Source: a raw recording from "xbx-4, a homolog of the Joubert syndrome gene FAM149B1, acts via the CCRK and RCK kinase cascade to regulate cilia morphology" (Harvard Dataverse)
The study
The authors film GFP-tagged XBX-4 in sensory cilia of live worms, wild type or mutant for dyf-18, which encodes the worm CCRK kinase. Amphid, phasmid and AWA cilia were recorded for kymographs and particle velocities.

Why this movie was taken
It is one of several recordings of amphid cilia in the head of dyf-18 mutants, for comparison with wild type. All recordings were deposited, including ones the authors did not use, so particle movement should not be assumed. Grey is XBX-4::GFP, inferred from the file name to be expressed from the xbx-4 promoter; dendrites and tissue autofluorescence may also be visible. Single plane, one channel (488 nm), 512 x 512 px, 0.133 µm per pixel; 198 frames, 0.302 s apart, 0 to 59.5 s, each the mean of three raw frames. Lightly smoothed, fixed contrast with gamma 0.51, no bleach correction; the brightest spots may clip. Probably motion-aligned before deposit, so shifting black borders and whole-image jumps or rotations can be artefacts. No stimulus recorded; age, immobilisation and orientation unknown.

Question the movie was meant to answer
Where is XBX-4::GFP in amphid cilia without functional DYF-18, and does any of it move along them, and if so how fast?

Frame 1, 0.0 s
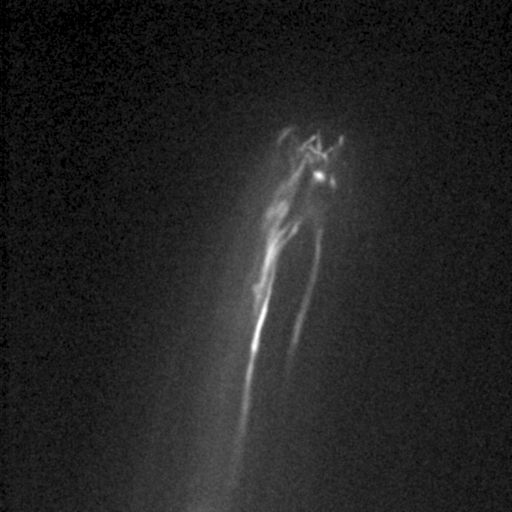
The amphid is a paired sense organ in the worm's nose. Each side has twelve sensory neurons whose dendrites run forward and end in cilia; eight send theirs into a channel formed by sheath and socket glia [PMC13732483]. In wild-type channel cilia, kinesin-II and OSM-3 carry intraflagellar transport (IFT) trains from base to tip, and dynein-2 brings them back. In other work, DYF-18, the worm CCRK, potentiates the kinase DYF-5, and losing either lengthens cilia, partly through altered IFT [PMC9391949]; here DYF-18 is missing. The test is whether XBX-4 still enters these cilia and rides this transport.

At the start, XBX-4::GFP is spread along the neurons rather than confined to one ciliary compartment. It fills a long process tapering toward the cell bodies, almost certainly a dendrite bundle, with a strong enrichment about 7 µm long. Farther forward the bundle splays, swells about 10 µm behind the nose, then narrows into a bundle about 8 µm long. The swelling and narrowing bundle have the layout expected of ciliary bases and channel cilia, also seen in wild-type recordings from this study. The crooked filaments at the nose may be protruding amphid cilia or endings of neighbouring sensory neurons. Bent cilia would fit the mutation, but wild type also shows bright spots near the nose and thin arcs at its margin, so neither feature alone marks the mutant. The fainter parallel process is probably another sensory dendrite, perhaps contralateral. A single frame cannot reveal transport.

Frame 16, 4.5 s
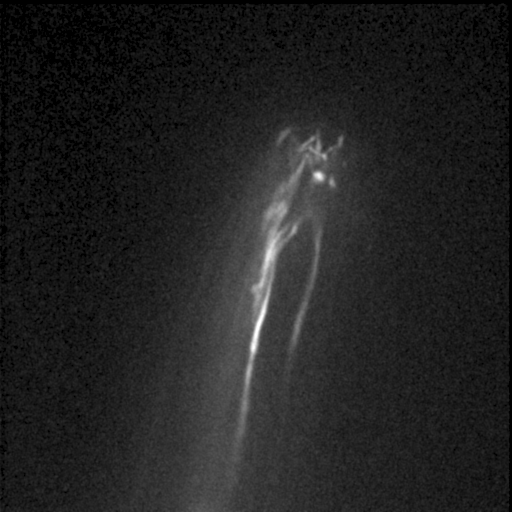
XBX-4 holds its distribution over these 4.5 s, so most of the visible pool is not travelling as a packet. Wild-type IFT trains run at roughly 0.5 to 1.3 µm/s in other work, so a train at those speeds would cover about 2 to 6 µm here. The long dendritic enrichment instead stays where it was, and so do the two compact accumulations near the nose. The first is therefore probably a standing local concentration or simply several dendrites overlapping in focus; the accumulations probably hold retained XBX-4.

The crooked filaments at the nose keep their bends, which makes a lasting shape more likely than momentary head motion. Their small changes in brightness and continuity are too slight to separate from focus shifts or noise, and no spot can be followed along them. This does not rule out transport: faint trains could be hidden by the steady signal in these thin, overlapping processes, and a kymograph would be needed to find them.

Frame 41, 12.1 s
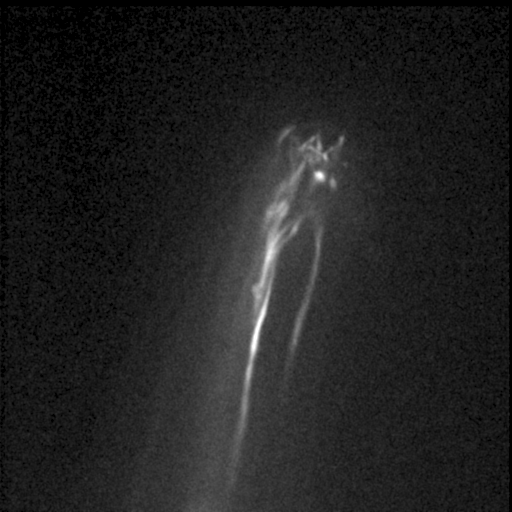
XBX-4 still holds a steady distribution, now tested over a longer stretch: in 7.6 s a train at typical wild-type IFT speeds would cover roughly 4 to 10 µm, about the length of an amphid channel cilium. Even so, the dendritic enrichment, the swelling where the bundle splays, and the two compact accumulations all keep their positions. The swelling may mark the ciliary bases, with the narrowing bundle ahead of it as the channel cilia, but no base marker is present to confirm this.

The main change is a single step at about 10.3 s. Within one or two frames the brightest accumulation gains about 12%, the swelling and the dendrite behind the enrichment about 8%, while the splayed bundle dims slightly. XBX-4 cannot reach such distant places together in under a second, so the head probably moved slightly through the focal plane. This small shift also explains why the dendrite bundle can be followed a little farther toward the cell bodies.

Staying in place does not mean that the molecules are fixed; XBX-4 could enter and leave these pools at matching rates. The crooked filaments keep their layout, and no travelling particle can be traced by eye.

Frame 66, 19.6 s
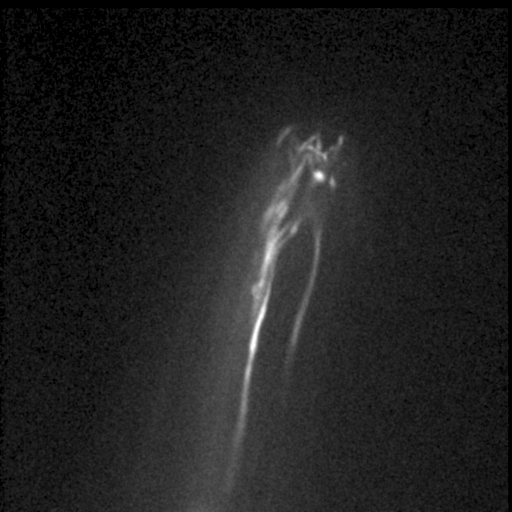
XBX-4 still shows no net redistribution: the dendritic enrichment, the swelling where the bundle splays and the accumulations near the nose all persist at about 20 s. This helps explain the dendritic enrichment. A freely diffusing protein, at a few µm²/s, would largely even out a 7 µm excess within several seconds to tens of seconds. The stretch is therefore probably not a passing surplus of soluble XBX-4. Binding or slow membrane-associated movement could hold it there, or overlapping dendrites and a locally better focus could make an even pool look concentrated.

The filament beside the nose looks more broken in this single frame, but its course is the same once neighbouring frames are taken together. The gaps are therefore mostly noise in a dim process, not growth, loss or XBX-4 arrival. No particle can be followed along a cilium by eye, so transport is neither shown nor excluded. The brightest accumulation may be clipped, which could hide turnover within it.

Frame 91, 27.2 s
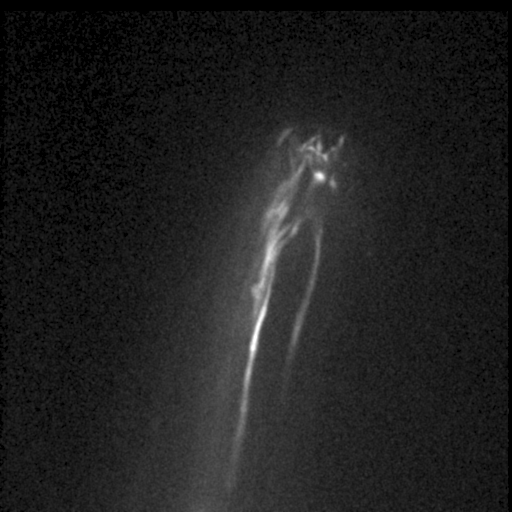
XBX-4 still does not visibly redistribute: through 27 s the dendritic enrichment, the swelling where the bundle splays and both accumulations near the nose stay in place, and the crooked filaments keep their layout. No particle can be followed along a cilium by eye.

Since 19.6 s the whole labelled head has lost about 3% of its XBX-4::GFP signal. The loss is shared by every compartment, from 2% in the rear dendrite to 6% in the smaller accumulation, and nothing brightens to match. This argues against XBX-4 moving from one compartment to another and fits photobleaching, uncorrected here, with perhaps a slight focus drift adding to the loss in the accumulations. Any fresh XBX-4 arriving from unexposed parts of the neurons is too slow to offset it fully, but the loss is too small to estimate turnover. Without DYF-18, XBX-4 is still present along the dendrites and probably in cilia.

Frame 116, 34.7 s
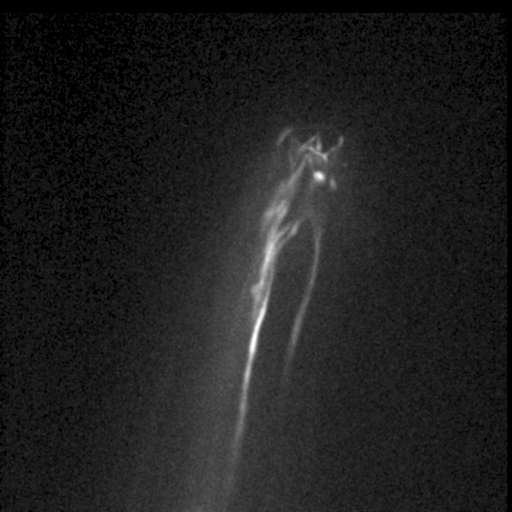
XBX-4 still shows no net redistribution at 35 s: the dendritic enrichment, the swelling where the bundle splays and both accumulations near the nose stay in place. No particle can be followed along a filament by eye.

The crooked filaments at the nose keep the same bends and joins. In this frame they can be traced nearly unbroken to one another, as they can when frames are averaged at earlier times, so XBX-4 probably lies along much of these processes and their apparent gaps need not mark sites that lack it. If they are cilia, a continuous resident pool like this is just the background that would hide faint IFT trains.

Most parts of the neurons lose another 1 to 4% of signal over this interval, while the rear of the main dendrite bundle hardly changes. No advancing front of XBX-4 crosses the neurons. The slow, shared loss again fits photobleaching, without a need for movement of XBX-4 or a tilt of the head.

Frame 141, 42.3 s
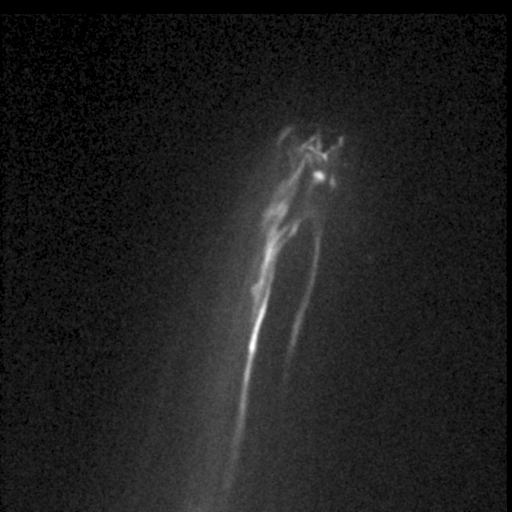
XBX-4 still shows no net redistribution at 42 s: the dendritic enrichment, the swelling where the bundle splays and both accumulations near the nose keep their positions, and the crooked filaments keep their bends. No particle can be followed along a filament by eye.

The filaments, swelling, parallel dendrite and accumulations, together with the main dendrite bundle, are 2 to 5% dimmer than at 34.7 s. No compartment recovers, so this is one more step in a steady, neuron-wide loss of about 0.4% per second since the small focus step near 10 s. Photobleaching is the simplest cause, and the loss gives no sign of XBX-4 passing from dendrite to cilium.

A retained pool therefore remains the best description of most visible XBX-4 in this dyf-18 mutant. It says little about a minor moving fraction, and this steadiness cannot by itself be attributed to loss of DYF-18.

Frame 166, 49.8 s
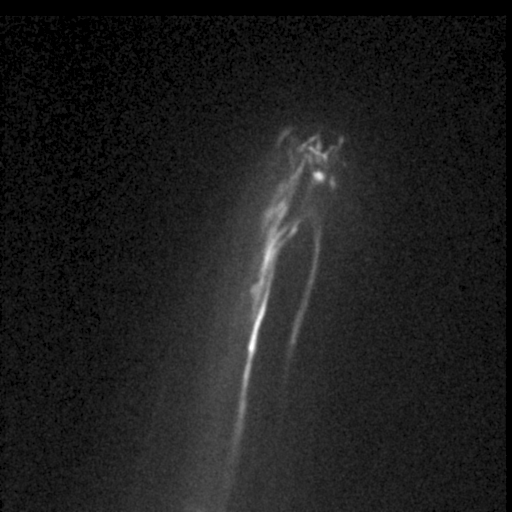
XBX-4 shows no net redistribution through 50 s, and the two accumulations near the nose are now the most informative structures. Their spacing has stayed at about 2.0 µm, within 0.1 µm, since the start. As whole bodies they therefore move relative to each other at no more than a few nanometres per second, far below IFT speeds. They are probably anchored or trapped pools rather than stalled-and-restarting trains, though single molecules could still exchange through them.

The swelling keeps the two or more strands it has shown throughout, which favours several neighbouring dendrite endings or ciliary bases over one expanded compartment. The main bundle and most other parts continue their slow dimming of a few per cent, with no local fading that would suggest XBX-4 leaving one compartment. No particle can be followed along a filament by eye, so a faint moving fraction remains neither shown nor excluded.

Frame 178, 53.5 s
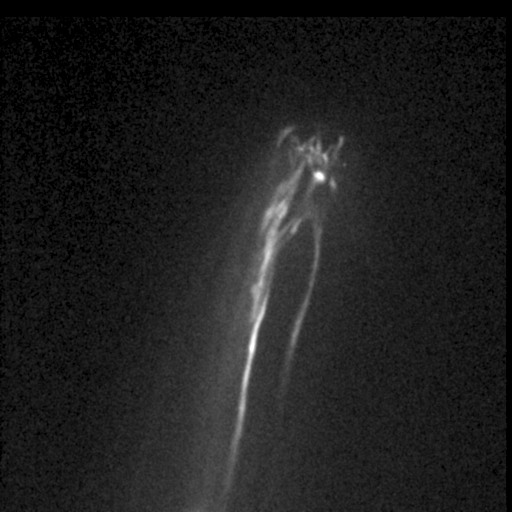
XBX-4 stays where it was, while a small shift of the head probably brings a slightly different layer of neurons into focus. From 49.8 to about 52.9 s the pattern is nearly constant. By 53.5 s the brightest accumulation, the swelling and the dendrite behind the enrichment have all brightened sharply, reaching about 50% above their previous level within the next half second, while the splayed bundle and the forward part of the enrichment dim by about 8%. XBX-4 would need tens of µm/s to pass between regions roughly 20 µm apart in this time, far beyond IFT or diffusion.

This weakens my earlier case for binding in the enrichment: its brightness evidently depends on which overlapping dendrites are in focus. The parallel dendrite gains only about 5% and stays well below its starting level, so photobleaching remains the likely cause of the earlier shared dimming.

At the nose, the joined central filaments give way to a more beaded set and an outer filament appears straighter: other processes, not reshaped cilia. In the 42 s of steady focus before the shift, no train carrying about 5% or more of the local signal ran repeatedly along the narrowing bundle of probable channel cilia. A weaker correlation moves tipward there at about 0.6 µm/s, in both halves of that period and not in the dendrites. It could be a small IFT-borne fraction, but it is close to the noise.

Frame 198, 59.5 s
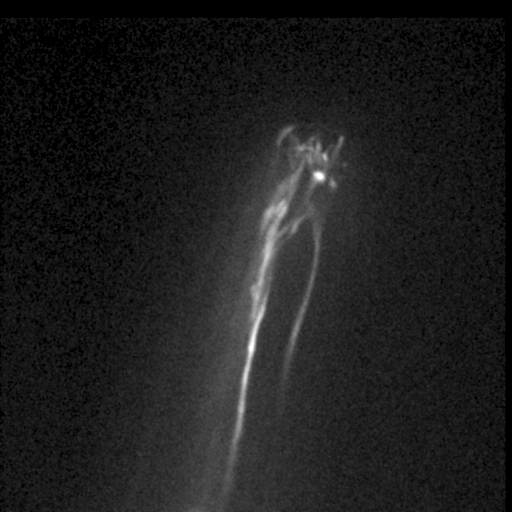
XBX-4 holds its distribution to the end: the focal layer that appeared at 53.5 s persists, with the curved outer filament, the strands of the swelling and both accumulations all still in place and their signal changing by only a few per cent. The most distinct bead among the central filaments, just ahead of the brightest accumulation, also keeps its position for 6 s, in which a typical wild-type IFT train would cover about 3 to 8 µm. It is therefore probably a local concentration or a crossing of filaments, not a moving train.

The dendritic enrichment now grades over about 12 µm, because the stretch behind it has come into focus. Its apparent length thus depends on the focal layer, which further favours overlapping, partly focused dendrites over a bound patch of XBX-4. A faint strand runs back from the brightest accumulation toward the parallel dendrite, so that accumulation may belong to a cilium or dendrite ending of its own.

In this dyf-18 mutant, XBX-4 is present in dendrites and probably cilia, mostly as a standing pool. No velocity can be read by eye in these last seconds, which are too short to test for a small moving fraction.

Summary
Amphid neurons send dendrites to the nose, where their cilia sense chemicals. In other work, kinesin-II and OSM-3 carry IFT trains to the ciliary tips, dynein-2 returns them, and DYF-18 CCRK acts with DYF-5 to restrain ciliary length, partly through IFT [PMC9391949].

In this dyf-18 mutant, XBX-4 lies along dendrites, in a swelling of strands about 10 µm behind the nose (probably ciliary bases), in the narrowing bundle ahead of it (probably channel cilia), in crooked filaments at the nose, and in two compact accumulations. These pools stay in place for the whole minute; the two accumulations keep their 2 µm spacing to within about 0.1 µm.

Two abrupt changes, a small one at 10.3 s and a large one between 52.9 and 53.8 s, brighten distant regions together while others dim. Slight head shifts through the focal plane explain them; XBX-4 movement cannot. Between them all compartments dim together, by about 0.4% per second over the whole head, as expected of photobleaching. Most visible XBX-4 is therefore a standing pool, though molecules may still exchange through it.

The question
Partly. Without functional DYF-18, XBX-4 is present in dendrites, in probable ciliary bases and cilia, and in accumulations near the nose. Ciliary identity remains inferred, because no base or axoneme marker is present. Two wild-type recordings also show XBX-4 in dendrites, probable ciliary bases and bright spots near the nose, so none of these locations is peculiar to the mutant.

Movement is not settled. No particle can be followed by eye. Kymographs from every frame of the steadiest 42 s rule out frequent trains carrying about 5% or more of the local signal in the probable channel cilia. Weaker trains, or any in the short crooked filaments, could be missed. A faint tipward correlation at about 0.6 µm/s runs along the channel cilia but not the dendrites. It could be a small moving fraction at a speed typical of IFT, but it is close to the noise, no base-ward counterpart is clear, and I would not report it as a measured velocity. One wild-type recording analysed the same way gave no clear trains either, so these data show no DYF-18 effect on movement.

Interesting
1. The brightest accumulation lies about 6 µm behind the foremost filaments. From 53.5 s a faint strand seems to join it to the parallel dendrite, so it could be XBX-4 held in that neuron's cilium or at its base. Low to moderate confidence: the strand could merely overlap it, and wild type has bright spots near the nose too. Base and IFT markers with z-stacks would place it; FRAP would measure exchange.

2. The dendrite bundle carries a small side bulge about 20 µm behind the nose, visible at 0 s and less distinct by 59.5 s, after the focus shift. It could be a dendritic varicosity holding cargo or a dendrite ending short of the nose. Low confidence in either. Single-neuron membrane labels and a ciliary-base marker would distinguish them.

3. The filaments at the nose keep their bends until the focus shift at 53 s. Another dyf-18 recording, apparently of the same animal, shows the same layout, suggesting lasting shape. Moderate confidence that the shape is stable, low that the mutation causes it: they may belong to other sensory neurons, and thin arcs at the nose margin also occur in wild type. Compare wild type and DYF-18 rescue using z-stacks or electron microscopy.

